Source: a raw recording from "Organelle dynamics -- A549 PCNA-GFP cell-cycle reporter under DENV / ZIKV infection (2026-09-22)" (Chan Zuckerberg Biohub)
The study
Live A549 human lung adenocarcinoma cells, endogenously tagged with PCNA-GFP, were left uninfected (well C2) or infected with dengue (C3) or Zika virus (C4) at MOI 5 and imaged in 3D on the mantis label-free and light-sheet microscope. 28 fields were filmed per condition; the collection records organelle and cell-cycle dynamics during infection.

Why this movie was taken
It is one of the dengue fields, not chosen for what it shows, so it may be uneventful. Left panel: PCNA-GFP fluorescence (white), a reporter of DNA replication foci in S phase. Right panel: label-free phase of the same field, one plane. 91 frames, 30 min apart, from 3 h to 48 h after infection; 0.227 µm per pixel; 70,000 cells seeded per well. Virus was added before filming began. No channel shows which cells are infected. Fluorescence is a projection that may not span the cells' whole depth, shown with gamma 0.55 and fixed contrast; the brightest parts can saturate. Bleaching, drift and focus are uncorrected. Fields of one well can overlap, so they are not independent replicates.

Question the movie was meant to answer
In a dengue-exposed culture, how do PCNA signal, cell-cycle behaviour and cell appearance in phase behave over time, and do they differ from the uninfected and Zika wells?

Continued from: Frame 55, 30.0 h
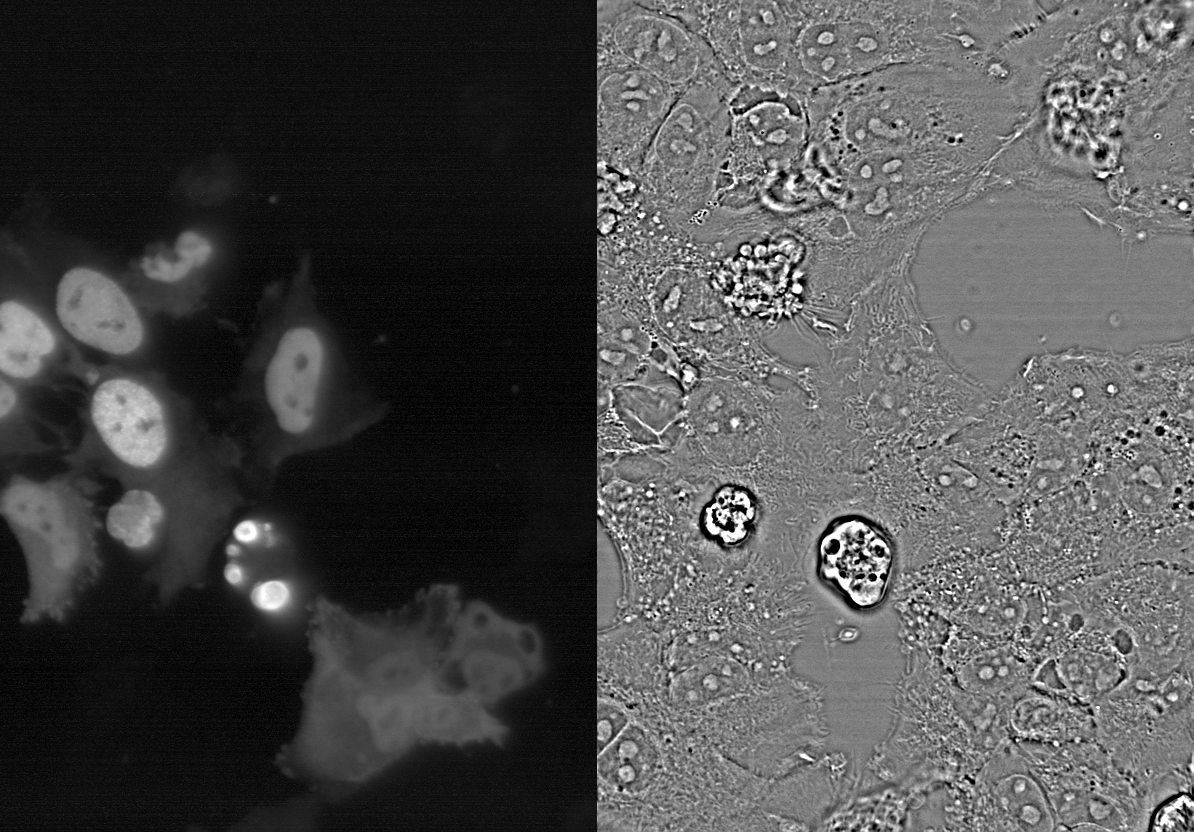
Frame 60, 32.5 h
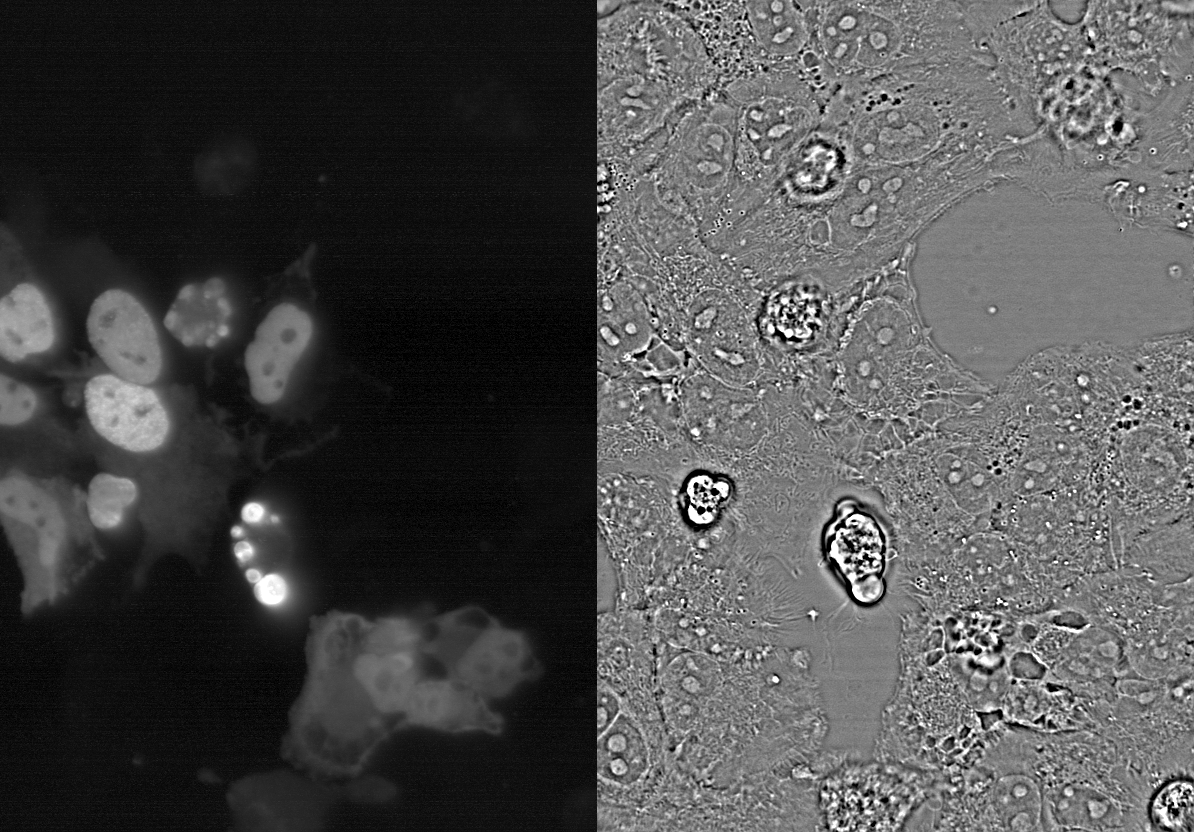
Cell loss continues, and the newest collapses now look more like true apoptosis. The former G1 nucleus that condensed at 30 h breaks up by 30.5 h. Its PCNA then settles into rounded bodies around a dim centre and never returns to an intact nucleus, which strongly supports death outside S phase. The two earlier victims stay compact: one shrinks to three lobes, while the post-G2 cell keeps bright PCNA bodies and grows a smooth terminal bleb, so its fragments have not released their contents.

Another cell, in the weakly labelled lower group, contracts and blebs between 30.5 and 31 h without respreading by 32.5 h. It is probably one of the corner cell's two daughters, failing about 5.5 h after the division that followed that cell's long G2. Near the top, the angular cell compacts into a small refractile body, making its death more likely. Beside the gap, a labelled cell draws in its cytoplasm, leaving thin processes around an intact nucleus: stress or ordinary movement.

The bright nucleus has neither regained foci nor divided; its fine grain is unchanged since about 27 h. In phase, an upper-right cell rounds by 31.5 h and flattens by 32.5 h, possibly dividing. Mounting loss fits dengue cytotoxicity, but infection is unmarked.

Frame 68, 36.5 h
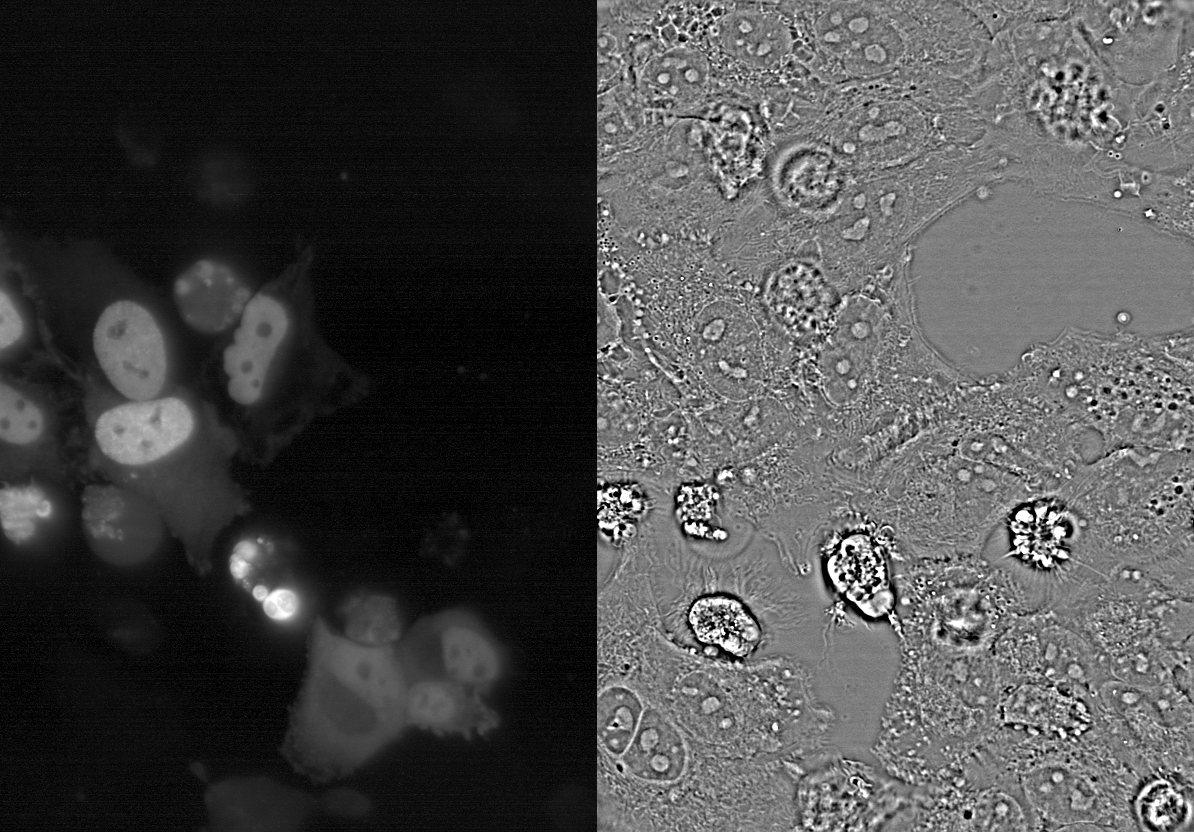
The dying cells are now losing membrane integrity, and more cells are joining them. The G1 cell that collapsed at 26.5 h stays as compact lobes through 33 h, then by 34 h balloons into a smooth, dim sphere with only a granular PCNA cluster. The later G1 victim swells more gradually, its bright bodies fading into diffuse signal, and near the top a compact refractile body becomes a larger, low-contrast sphere. This is probably secondary necrosis: without phagocytes, apoptotic cells leak, take up water and lose soluble protein. The post-G2 victim keeps bright PCNA bodies, though they bunch together.

The other probable daughter of the 15 h division, flat and without foci through 32.5 h, contracts into a persistent blebbing ball by 33 h. Both sisters have thus collapsed without reaching S phase, about 11.5 and 18 h after mitosis. In phase, three more cells collapse by 33, 34 and 35 h without clear respreading, so loss is accelerating locally, consistent with late dengue cytotoxicity but unproven.

Division has not ceased: a droplet-bearing cell below the gap rounds on retraction fibres at 33 h and appears as two spread bodies by 33.5 h. The bright nucleus stays intact and undivided, almost 10 h after its foci faded, and neighbouring nuclei remain intact.

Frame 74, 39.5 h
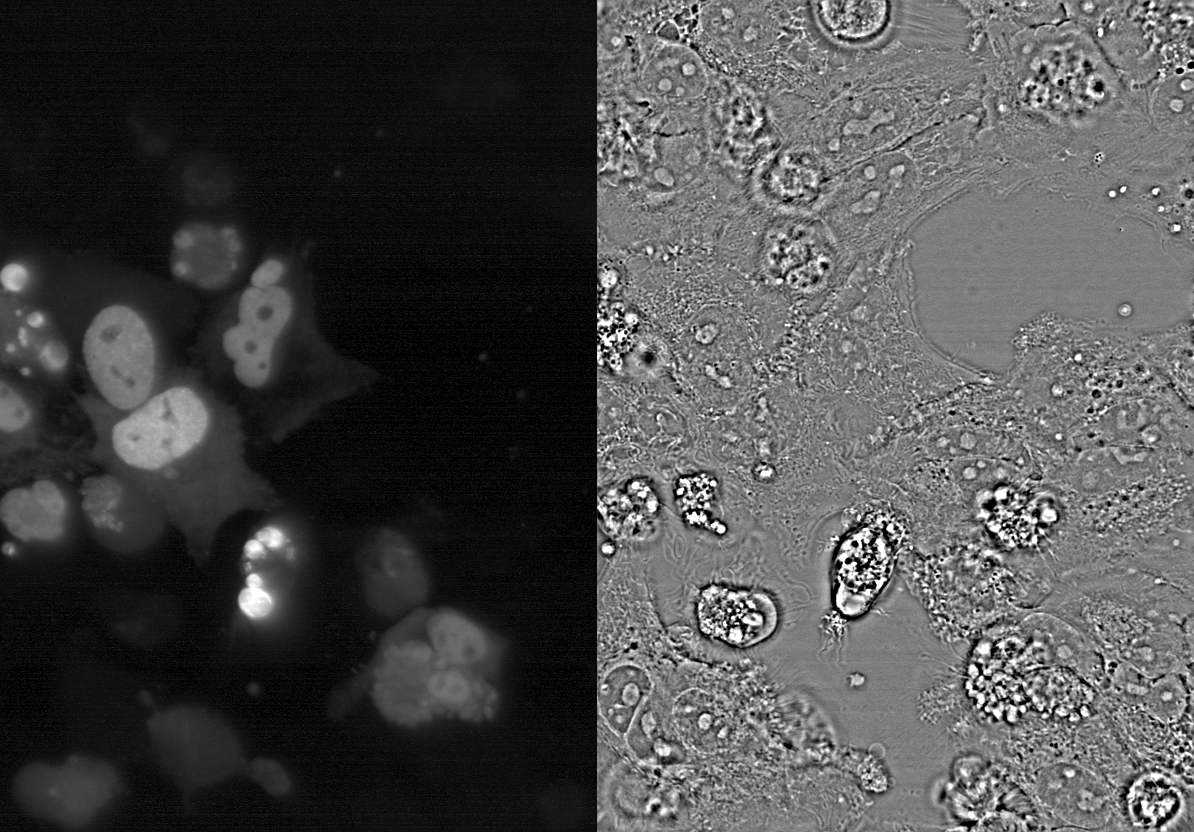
A cell that had entered S phase dies without a visible mitosis. The upper nucleus at the left edge, probably the daughter whose foci vanished by 28.5 h, is still smooth at 37.5 h. Its PCNA condenses inside a blebbing cell by 38–38.5 h and is split among separate bright bodies by 39 h, strongly suggesting apoptosis about 9.5 h after its replication ended. Its lower neighbour survives.

The broad lower cell with PCNA-poor spaces stays spread through 39 h, then contracts into a blebbing mass by 39.5 h; death is likely but needs follow-up. Above it, an already compact cell swells into a dim sphere, another probable secondary necrosis. The first post-G2 victim still retains bright fragments.

The lobed nucleus pushes out a PCNA-filled bud from 37 h that is nearly separate by 39.5 h, perhaps from a weakened lamina or cytoskeletal squeezing; in other work, dengue-infected A549 cells had about half the normal cytoplasmic-fraction lamin B1 at 28 h (PMC3966871). The bright nucleus remains undivided, with only fine grain, more than 12 h after losing its foci. In phase, smooth cells round on retraction fibres at the lower edge by 38.5–39 h and at the top edge by 39.5 h, probably entering mitosis, so division may persist amid the deaths.

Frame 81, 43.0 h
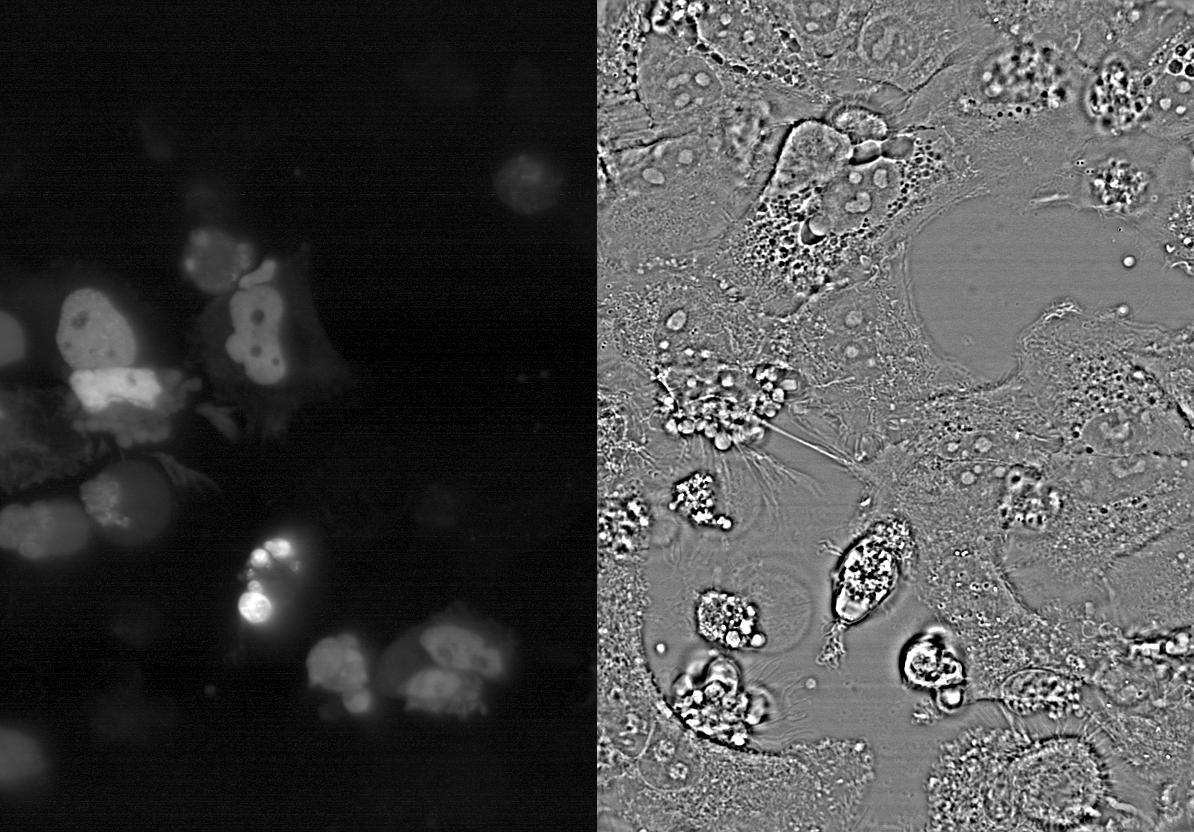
The long-undivided bright cell now fails abruptly. It stays spread through 42.5 h, its nucleus only slightly notched from about 41 h, then by 43 h it pulls into a blebbing mass trailing retraction fibres. PCNA stays in a flattened nucleus pressed against its neighbour and nucleoli are still visible, so this is not mitosis. Early apoptosis is likely, more than 21 h after it entered S and about 16 h after its foci faded, but one time point cannot exclude recovery.

The broad lower cell does not respread: it shrinks into a compact body with blebs, strengthening its death reading. The swollen corpse above it probably detaches, since it disappears as a similar sphere appears by the gap at 40 h and drifts on. The left-edge apoptotic fragments give way to a larger, smoother body, probably secondary necrosis. In phase, another lower cell collapses by 42 h.

Division continues above. The top-edge round cell shows two bodies at 40 h. Below it, another cell rounds from 41 h among neighbours filled with vacuole-like spaces and is split into two bodies of unequal outline by 43 h, probably a mitosis lasting about 2 h. The lobed nucleus survives, its bud now apparently detached.

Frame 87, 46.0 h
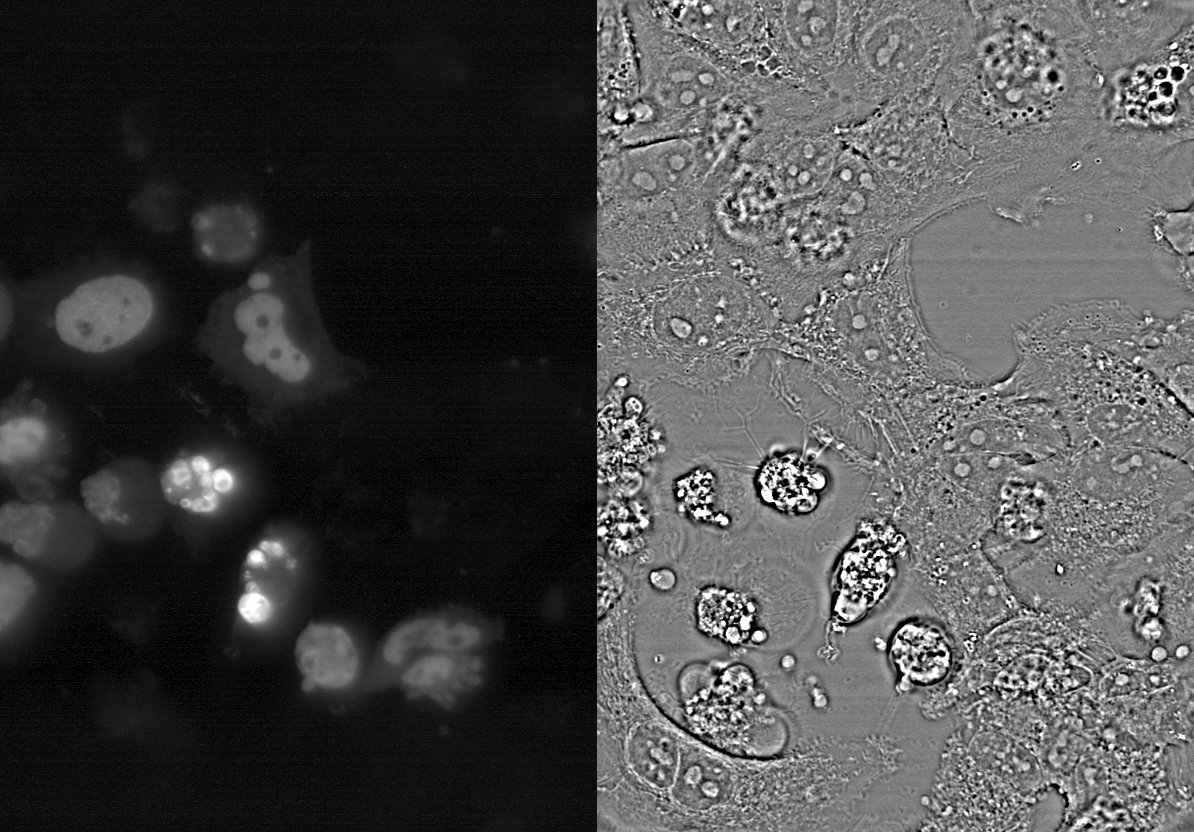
The cell that failed at 43 h did not recover. It completes apoptosis: by 43.5 h its flattened nucleus has split into several PCNA-rich globules, and by 44 h the cell has pulled off its retraction fibres and moved away from its neighbour. From 44.5 h it stays a compact ball whose bodies look increasingly ring-like, probably because condensed chromatin excludes PCNA. Nuclear breakup thus took about 30 min, after more than 21 h without division. Freed from this contact, the neighbouring nucleus rounds into an oval; its faint speckling is too weak to call S phase.

At the left edge, a spread cell contracts between 45.5 and 46 h into a blebbing mass with a bright PCNA core. It is probably the remaining smooth daughter, whose nucleus had slipped just outside the field, and its death is likely but unconfirmed. The broad lower victim rounds into a smoother ball, while a nearby corpse inflates a clear bleb, suggesting failing volume control.

Among the upper cells, the two bodies from the recent rounding flatten by 44.5 h, as daughters would, and the clear spaces around them fade, so those were transient. Near the lower edge, a cell rounds at 43 h and has respread by 43.5 h, possibly another mitosis. The lobed nucleus survives.

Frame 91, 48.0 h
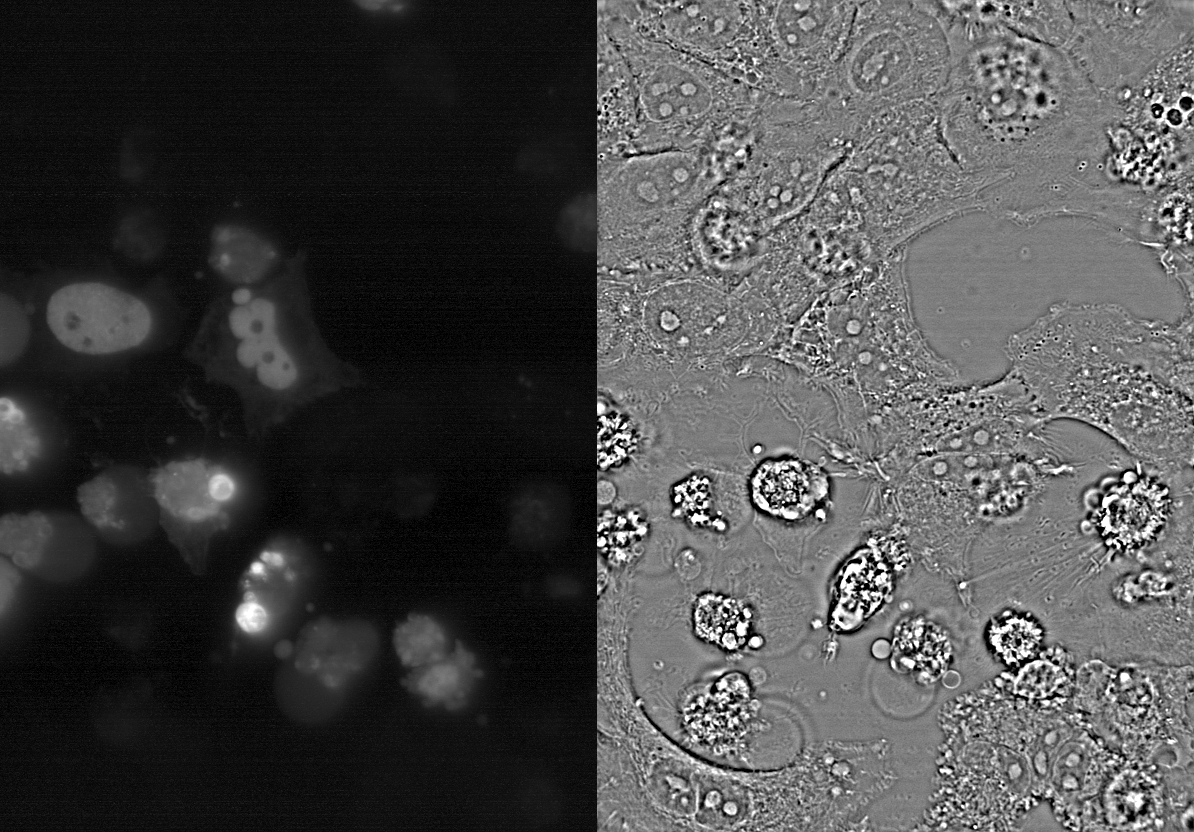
The infected-well culture ends with dying cells breaking down faster than survivors divide. The broad lower victim goes from smooth ball to secondary necrosis within 30 min: by 46.5 h it sheds blebs and inflates a clear sphere that fills with dim PCNA, as its volume control fails. The apoptotic cell that failed at 43 h keeps ring-like bodies through 47 h, then by 47.5 h PCNA is spread through its still-refractile body, leaving one bright ring. Its nuclear fragments have probably leaked while the plasma membrane still retains much of the protein.

New collapses continue. Beside the broad victim, a nucleus arched over a blebbing mass contracts by 47 h, leaving two compact bodies. In phase, a large, weakly labelled flat cell shrivels by 47.5 h and balls up on retraction fibres by 48 h, opening a gap. The left-edge cell does not respread and gains ring-like PCNA bodies, supporting apoptosis.

The oval and lobed nuclei stay intact without clear foci. Late clustered loss fits dengue cytotoxicity, but only the control wells can test it.

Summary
PCNA-GFP gathers into foci where DNA is being copied and spreads through the nucleus outside S phase, so it follows each labelled cell's cycle. Early on, these A549 cells cycled asynchronously: foci coarsened and dissolved, PCNA filled the cell at envelope breakdown, and daughters slowly regained nuclear PCNA. Labelled divisions came at about 6, 7.5 and 14.5–15 h, each after a G2 of only 1–1.5 h. The two S phases seen from start to coarse late-S finish lasted 13 and 14 h. One daughter entered S at 17.5 h, and a probable long-waiting cell at 21.5 h.

Three other nuclei lost their foci without a coarse late-S stage: the oval one at 15.5 h, the bright long-waiting one at 26–27 h, about 5 h after it started, and the left-edge daughter by 28.5 h. None divided afterwards. From about 20 h, two cells held in G2 for about 5.5 h: the corner cell divided at 25–25.5 h and the central cell died at 25.5–26 h. Labelled G1 cells collapsed at 26.5, 30 and 33 h, two of them probably sisters. Nuclei split into PCNA-rich bodies, and from about 34 h many corpses swelled, probably through secondary necrosis. By 48 h, corpses and gaps occupied much of the lower field, but flat, intact cells remained, mostly above.

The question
This movie answers partly. It describes dengue-exposed cells well: active replication at 3 and 9.5 h, smooth nuclei in prolonged G2 at 22 h, apoptotic fragmentation at 32.5 h, and widespread rounded, granular or swollen cells at 48 h. I saw no new S entry among labelled cells after 21.5 h and no clear foci after about 28 h, though weakly labelled cells probably divided as late as 43 h. Against two uninfected fields of the same experiment, the contrast is clear but rests on few cells: there S entry continued to at least 31 h, late-S foci were still seen after 45 h, eight labelled cells lost nuclear PCNA, probably at mitosis, 1–4.5 h after S phase, and the gaps filled with few corpses. One Zika field also gathered corpses and misshapen nuclei. Fewer replication foci and more death therefore fit infection, but it is unmarked here, and fields within a well are not replicates. In other work, dengue-infected A549 cells at the same MOI had less CDK1, CDK2, CDK4 and cyclin B1 at 28 h (PMC3966871), which could slow cycling.

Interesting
1. Three nuclei lost replication foci without the late-S enlargement that normally peaks at the end of S phase (PMC5464964), and none divided: two later died and one was intact 32.5 h later. Replication may have stopped unfinished. The loss of foci is secure; incomplete replication is a guess. Measure DNA content and nucleotide incorporation with a dengue reporter and a γH2AX stain in all wells. G2 length is a weaker sign, since uninfected cells also ranged up to 4.5 h.

2. Apoptotic corpses lost PCNA differently. The post-G2 victim of 26 h still held bright bodies at 48 h, whereas the G1 victims and the left-edge daughter that had been through S swelled and dimmed within about 4–9 h. Cell-cycle stage alone therefore does not explain it; PCNA amount or membrane integrity could. I am moderately sure of the contrast. Film with a caspase-3 reporter and a membrane-impermeant dye, with and without a caspase inhibitor.

3. A surviving nucleus became lobed and budded a PCNA-filled body from 37 h; both persist at 48 h. A weakened lamina or squeezing by neighbours is possible. The shape change is clear, but full separation is uncertain in projection. Test with lamin and DNA labels in 3D, actomyosin inhibition and dengue staining.

